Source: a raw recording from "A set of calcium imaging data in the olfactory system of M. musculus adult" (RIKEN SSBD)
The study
Two-photon calcium imaging in living adult mice of sensory neuron cell bodies, their axon terminals in olfactory bulb glomeruli, and mitral/tufted cells. The collection compares activity during nasal airflow (natural breathing, artificial sniffing or continuous flow) and during odors at several dilutions.

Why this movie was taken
It is one odor trial in a tracheotomized mouse under artificial sniffing, one cycle per 0.6 s (inferred). GCaMP3 (brighter when calcium rises) is in mitral/tufted cells, probably dendrites in glomeruli (inferred). Benzaldehyde 1:100 (inferred from the label) lasts 12 s; onset is unrecorded, inferred at about 55 s, so offset is about 67 s. Both panels show the same 509 x 24 µm strip, 0.66 µm per pixel, enlarged 3x. Top: fluorescence, fixed contrast, lightly smoothed. Bottom: blurred dF/F against 48-53 s: black no change, red +30%, yellow +80%, white +150% or more, blue -25%, cyan -50%. Frames average 3 scans, 0.106 s apart, from 48.0 to 75.9 s of an 81 s recording. Detector offset, motion and bleaching are uncorrected; there is no breathing trace.

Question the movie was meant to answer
Does fluorescence along the strip change around the odor period or with the sniff cycle, and if so where, when and in which direction?

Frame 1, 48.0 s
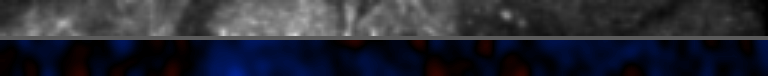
Mitral and tufted cells carry the olfactory bulb's output. Each typically sends an apical dendrite into one glomerulus, where it receives glutamate from sensory axons sharing one odorant receptor, while local interneurons inhibit both the axon terminals and the dendrites. Sensory neurons in mice can also respond to airflow pressure, so each artificial sniff may drive these dendrites even without odor. GCaMP3 reports the resulting calcium entry, smoothing spikes and synaptic input over hundreds of milliseconds. The trial asks whether benzaldehyde excites, suppresses or re-times this activity, glomerulus by glomerulus.

The strip appears to cross several glomeruli: patches of granular, GCaMP3-rich neuropil, the brightest about 85 µm across, are separated by darker gaps that are probably periglomerular cell layers or vessels. Compact bright spots in a dimmer stretch could be tufted cell bodies or dendrites cut across. Resting brightness mixes indicator content with calcium, so the bright patches need not be the most active.

The circuit is now in its pre-odor state. Calcium signal is near baseline nearly everywhere, and modestly below it across the brightest glomerulus. That coherent dip could be a trough between sniff-driven responses, though one frame cannot separate this from slow drift or tissue motion.

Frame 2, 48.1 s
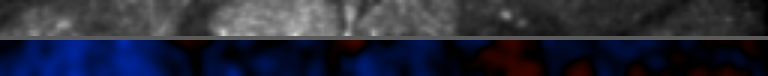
The pre-odor circuit shows no large calcium event here, but the low point has passed from one glomerulus to another. The dim neuropil at the strip's left end, near baseline a moment ago, now reads about 10% below it across nearly its whole width, while the brightest glomerulus has come partway back, from about -6% to -3%. A rise of a few percent around the compact spots that may be tufted cells is too small to interpret.

Glomeruli can follow airflow at different phases of the sniff, so neighbours falling and recovering out of step is possible. The step is 0.1 s, a sixth of a cycle, and GCaMP3's half-decay at body temperature is roughly 130 ms in vitro (inferred from PMC4630588), so a 10% drop can follow a real fall in calcium. It fills the neuropil coherently, which argues against scan noise, and the tissue shows no matching sideways shift, though a small focus change remains possible. The quick partial recovery also makes slow drift a weaker explanation for the first dip; a sniff rhythm would have to repeat every 0.6 s.

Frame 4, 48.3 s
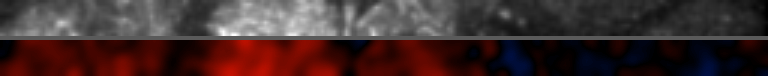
The mitral and tufted dendrites in three neighbouring glomeruli now appear to take up calcium together, before the inferred odor onset. The brightest glomerulus leads, reaching about +9% by 48.2 s while the left-end neuropil is still about 11% below baseline. By 48.3 s the leader averages about +16%, with parts above +20%, and the left end and the glomerulus on its other side have each risen to about +9%. The dim neuropil beyond the compact spots shows only flicker, and those spots do not join in.

Air entering the nose probably depolarizes sensory axons, whose glutamate excites these dendrites; stronger or earlier input could explain the leader. In other work, artificial or continuous airflow drove sensory axons in about half of glomeruli (reviewed in PMC13116878). A spontaneous burst is also possible. The outlines stay in place as they brighten, which argues against sideways movement but not a small focus shift.

The left end's dip lasted two frames before this rise, so it could be a trough between sniffs. Repetition near 48.9 s would support this.

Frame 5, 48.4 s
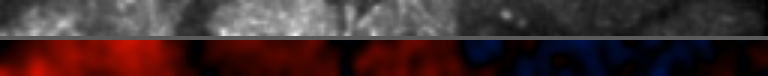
The calcium rise now peaks at different times in neighbouring glomeruli. The left-end neuropil, which lagged at 48.3 s, climbs to about +16% across almost its whole width, with parts above +20%, while the brightest glomerulus has already fallen back to half its previous rise. The glomerulus on its other side holds its modest increase near +9%. The cell-poor or vascular gaps between them stay near baseline, so the signal follows glomerular boundaries.

Each glomerulus pools axons carrying a different receptor, so one breath could drive their mitral and tufted dendrites with different delays, and local inhibition could then cut the leader short. This staggering weakens a single uniform focus shift as the cause. The leader loses half its rise in 0.1 s, about as fast as GCaMP3 can report at body temperature, so calcium entry there has probably stopped abruptly.

The dim neuropil beyond the compact spots is patchily just below baseline, too weak and uneven to call inhibition.

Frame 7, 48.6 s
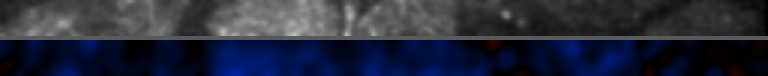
The mitral and tufted dendrites now lose their calcium signal in the order they gained it, completing what looks like one sniff cycle. The brightest glomerulus slips just below baseline by 48.5 s while the left-end neuropil is still about 7% above it. By 48.6 s the left end is also slightly below baseline, and the glomerulus on the leader's other side has followed. The leader is back in the coherent dip seen at 48.0 s, one 0.6 s period later, which supports a sniff rhythm, though a single cycle cannot prove it.

Because baseline averages over many sniffs, these negative values probably mark troughs, not suppression below rest. Between inhalations, sensory glutamate would wane and local inhibition could hasten the fall. The left end drops by nearly 20% of baseline in 0.2 s, which GCaMP3 can follow if calcium entry stops abruptly. Part of the dim neuropil also dips, by about 6%, so a small shared change in focus or background cannot be excluded, although the gaps between glomeruli barely change.

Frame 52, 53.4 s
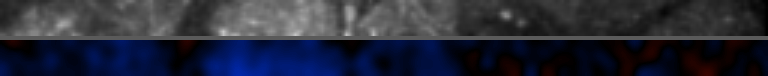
The mitral and tufted dendrites remain in the same pre-odor rhythm, with no lasting rise or fall in their calcium signal. Eight 0.6 s periods later, the brightest glomerulus and its neighbours are again in a trough, much as at 48.6 s. The intervening cycles repeat at 0.60 s: the left end swings by about 12% either side of its mean, the brightest glomerulus by about 10% and its neighbour by about 8%. The earlier order also repeats. The left end peaks about 0.1 s after the brightest glomerulus in most cycles, and the neighbour falls between them. This supports a sniff-locked rhythm over a spontaneous burst, with airflow probably driving sensory axons at receptor-specific delays.

The dim neuropil beyond the compact spots follows the leader only very weakly, by about 2%.

In the latest cycle the left end goes from about -13% to +10% within 0.2 s, a range GCaMP3 can follow. The tissue shows no comparable sniff-locked sideways movement, and the quiet gaps and opposing changes argue against a uniform focus shift.

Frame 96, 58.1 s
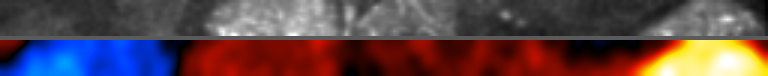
Benzaldehyde has probably now reached the nose, because nearly every glomerulus was first excited, and the mitral and tufted dendrites then split into sustained, adapting and suppressed groups. The far-end glomerulus, barely visible at rest, switched on at about 55.0 s, passed +100% within 0.2 s and now cycles at about +60-125%, probably driven by benzaldehyde-sensitive axons. A separate glomerulus between it and the compact spots leapt to about +70% at 55.2 s but fell below +20% within 0.7 s.

The left-end dendrites rose too, to about +36% at 55.2 s, then crossed below baseline at about 55.6 s. They lost their pulse and now average about 24% below baseline. Excitation followed by silence fits sensory axons that fire and then adapt or block; later inhibition could contribute. In other work, raising odor concentration often made glutamate input to these dendrites adapt strongly (PMC8059884).

The brightest-at-rest glomerulus still pulses, from near baseline to about +40%. Its neighbour jumped to about +90% on the first two sniffs but peaks near +30% by 57.9 s, so it too adapts. The far end peaks near their trough, about half a cycle apart. Sharp boundaries and opposite signs argue against a shared focus shift.

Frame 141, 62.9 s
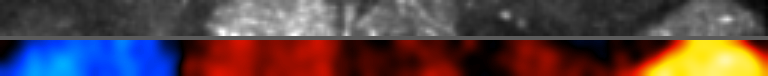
The odor-evoked split between glomeruli is sustained, while the excited side slowly weakens. At the far end, mitral and tufted dendrites still hold calcium high throughout the sniff, but now cycle at roughly +55-110% rather than +60-125%. Receptor desensitization, presynaptic inhibition of the axon terminals or bleaching could explain this partial decline.

The left-end dendrites have sunk slightly further and levelled off, averaging about 28% below baseline and reaching 40% at their deepest, with almost no pulse. This is deeper than their pre-odor troughs of about -15%, so they have probably lost ongoing sniff-driven activity, through lasting inhibition or weaker input.

The brightest-at-rest glomerulus still swings from near baseline to about +40%. Its neighbour, after its strong early response to the odor, now swings only from about -5% to +20%. Its average stays a little above baseline, so most of its added excitation has adapted away while the sniff rhythm persists.

The far end again dips as the brightest glomerulus peaks, supporting glomerulus-specific sniff phases. Each far-end fall loses nearly half of the odor-evoked rise in 0.2 s, a pace GCaMP3 can follow, so these swings probably report real emptying of calcium between sniffs.

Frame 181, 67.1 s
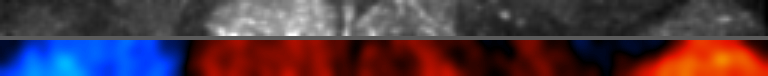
The excitation that benzaldehyde drove at the far end may now be ending, while the rest of the circuit still holds its odor state. Mitral and tufted dendrites there still reached about +100% early in this sniff, at 66.6 s. Calcium then declined over roughly 0.4 s to about +40%, just below the +43-56% troughs of the preceding sniffs, and stays there when the next rise is due. That timing fits sensory axons losing odor drive near the inferred 67 s offset. The fall itself is no slower or faster than in earlier sniffs; the new feature is the missing rise. Still, one missed rise could be a weak sniff or further adaptation.

The left-end dendrites remain about 28% below baseline on average and flat, so their suppression has not yet lifted. Recovery could lag because sensory adaptation, inhibition or odor clearance is slow.

The brightest-at-rest glomerulus still swings from near baseline to about +40%. Its neighbour goes from about -6% to +20%. During the odor the two mostly peak together, so the neighbour's small pre-odor delay has shrunk, perhaps because odor drive now sets their timing more than airflow alone.

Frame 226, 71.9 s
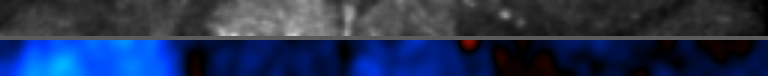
Benzaldehyde's excitation has ended in steps, and the circuit has not returned to its pre-odor rhythm. The far-end mitral and tufted dendrites fell to about +12% by 67.5 s, then pulsed on four successive sniffs, at about +29%, +26%, +18% and +13%, before settling at baseline by about 70.4 s. Each sniff probably still carried a little residual odor; shrinking transients after odor offset have been read this way in other work (PMC6597857).

The left-end dendrites stay flat at about 31% below baseline, roughly 5 s after the inferred offset. Because this outlasts the far-end response, inhibition needing continued excitation there is less likely as the cause. Adapted sensory axons, residual odor or slow presynaptic inhibition could all keep airflow drive low.

Suppression has also appeared in the middle, within about 0.6 s of the far-end collapse. The brightest-at-rest glomerulus dropped below baseline from about 67.7 s and pulses from about -20% to +4%, weaker than before odor. Its neighbour holds about 11-20% below baseline with only a small pulse, so its airflow response has nearly gone. Bleaching may contribute, but the far end and the gaps sit near baseline, which argues against uniform dimming.

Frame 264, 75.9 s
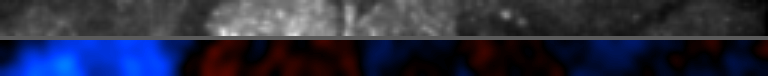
Roughly 9 s after the inferred odor offset, the circuit is edging back toward its airflow rhythm, and even the left-end glomerulus shows a first trace of it. In the neighbour of the brightest-at-rest glomerulus, mitral and tufted dendrites sit only about 12% below baseline at their trough and nearly reach baseline at their peak. Their pulse has regained more than half its pre-odor size and its short delay behind the leader, so airflow input was probably damped, not lost. The leader swings from about -16% to +5%, little changed in size from 71.9 s and still smaller than before odor.

The left-end dendrites remain deeply suppressed but have risen from about 32% to about 26% below baseline. From about 74 s they carry a faint pulse of about 2% either side, against 12% before odor, again about 0.1 s after the leader. This slow return fits sensory axons recovering from adaptation, or residual odor or presynaptic inhibition wearing off. Bleaching alone would not restore a pulse.

The far end stays near baseline. Across this trial, benzaldehyde therefore appears to excite that glomerulus reversibly, briefly excite and then persistently suppress the left end, and modulate sniff-locked activity between them.

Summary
Mitral and tufted dendrites collect receptor-specific sensory input in each glomerulus, while interneurons restrain them. Before odor (48-55 s), GCaMP3 pulsed in three neighbouring glomeruli every 0.60 s, by about 8-12% either side of the mean, with the left end peaking about 0.1 s after the brightest-at-rest glomerulus. Airflow probably drove this rhythm. The far-end glomerulus was nearly silent.

At about 55.0 s benzaldehyde apparently excited almost every glomerulus within 0.3 s: the far end to about +100%, the brightest glomerulus's neighbour to +94%, a separate glomerulus beside the far end to +71%, the brightest-at-rest glomerulus to +48% and the left end to +36%. They then diverged. The far end kept cycling, at about +60-130%, easing to +55-110% by 63 s. The neighbour and the separate glomerulus adapted within seconds or less. The left end crossed below baseline at 55.6 s, lost its pulse and averaged 28% below by 63 s. The brightest-at-rest glomerulus kept pulsing, up to about +40%.

Far-end excitation collapsed from about 66.8 s. Four shrinking pulses followed at 67.8, 68.5, 69.0 and 69.6 s, reaching baseline by about 70.4 s. The middle glomeruli undershot by up to 20% and partly recovered. The left end stayed suppressed to 75.9 s, though a faint pulse returned after about 74 s.

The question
Largely answered for direction, place and time. The odor-period change is clear: the far end rises from about 55.0 to 66.8 s, the left end rises for about half a second and then falls for the rest of the movie, and the middle glomeruli rise during odor and undershoot after it. Sniff-period modulation is also clear. It raises and lowers three glomeruli before odor, continues in the brightest-at-rest glomerulus and its neighbour during odor, and appears strongly at the far end, about half a cycle out of step with the brightest glomerulus. Three other benzaldehyde trials of the same field show the same onset burst, left-end suppression, undershoot and sniff timing.

Cause is less certain. Without breathing or odor-valve traces, neither true sniff phase nor odor latency can be measured, and there is no odor-free control trial. Sniff-locked sideways movement is far below a micrometre and the swings are within GCaMP3's speed, so movement is unlikely to create them; small focus changes cannot be excluded.

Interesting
1. The left end is excited for about half a second and then silenced, outlasting far-end excitation by at least 6 s. Its resting fluorescence was similar before each of the four trials, so the loss is reversible and not simply bleaching. Much of that resting signal may report ongoing sensory drive, removed when strongly activated sensory neurons adapt or block. In other work, suppression of these dendrites was nearly always accompanied by reduced glutamate input (PMC8059884), and habituation after prolonged odor was traced to the periphery (PMC4585128). Fairly sure of the sequence, unsure of the cause. Test: image axon terminals and dendrites together, lower the dilution, and block GABA-B receptors.

2. During odor, the far end dips as the brightest-at-rest glomerulus peaks, about 0.28 s apart in a 0.60 s cycle. Different receptor delays or inhibition between glomeruli could separate their outputs in time. Fairly sure of the timing, unsure of the cause. Test: record airflow, scan faster, vary sniff rate, and silence short-axon cells.

3. Far-end pulses shrink over four sniffs after the collapse. Residual odor clearing from the nose could explain this (a similar reading appears in PMC6597857), whereas slow GCaMP3 decay alone would not make repeated peaks. Fairly sure of the pulses, unsure of the source. Test: measure odor with a photoionization detector, and pause sniffing at offset.

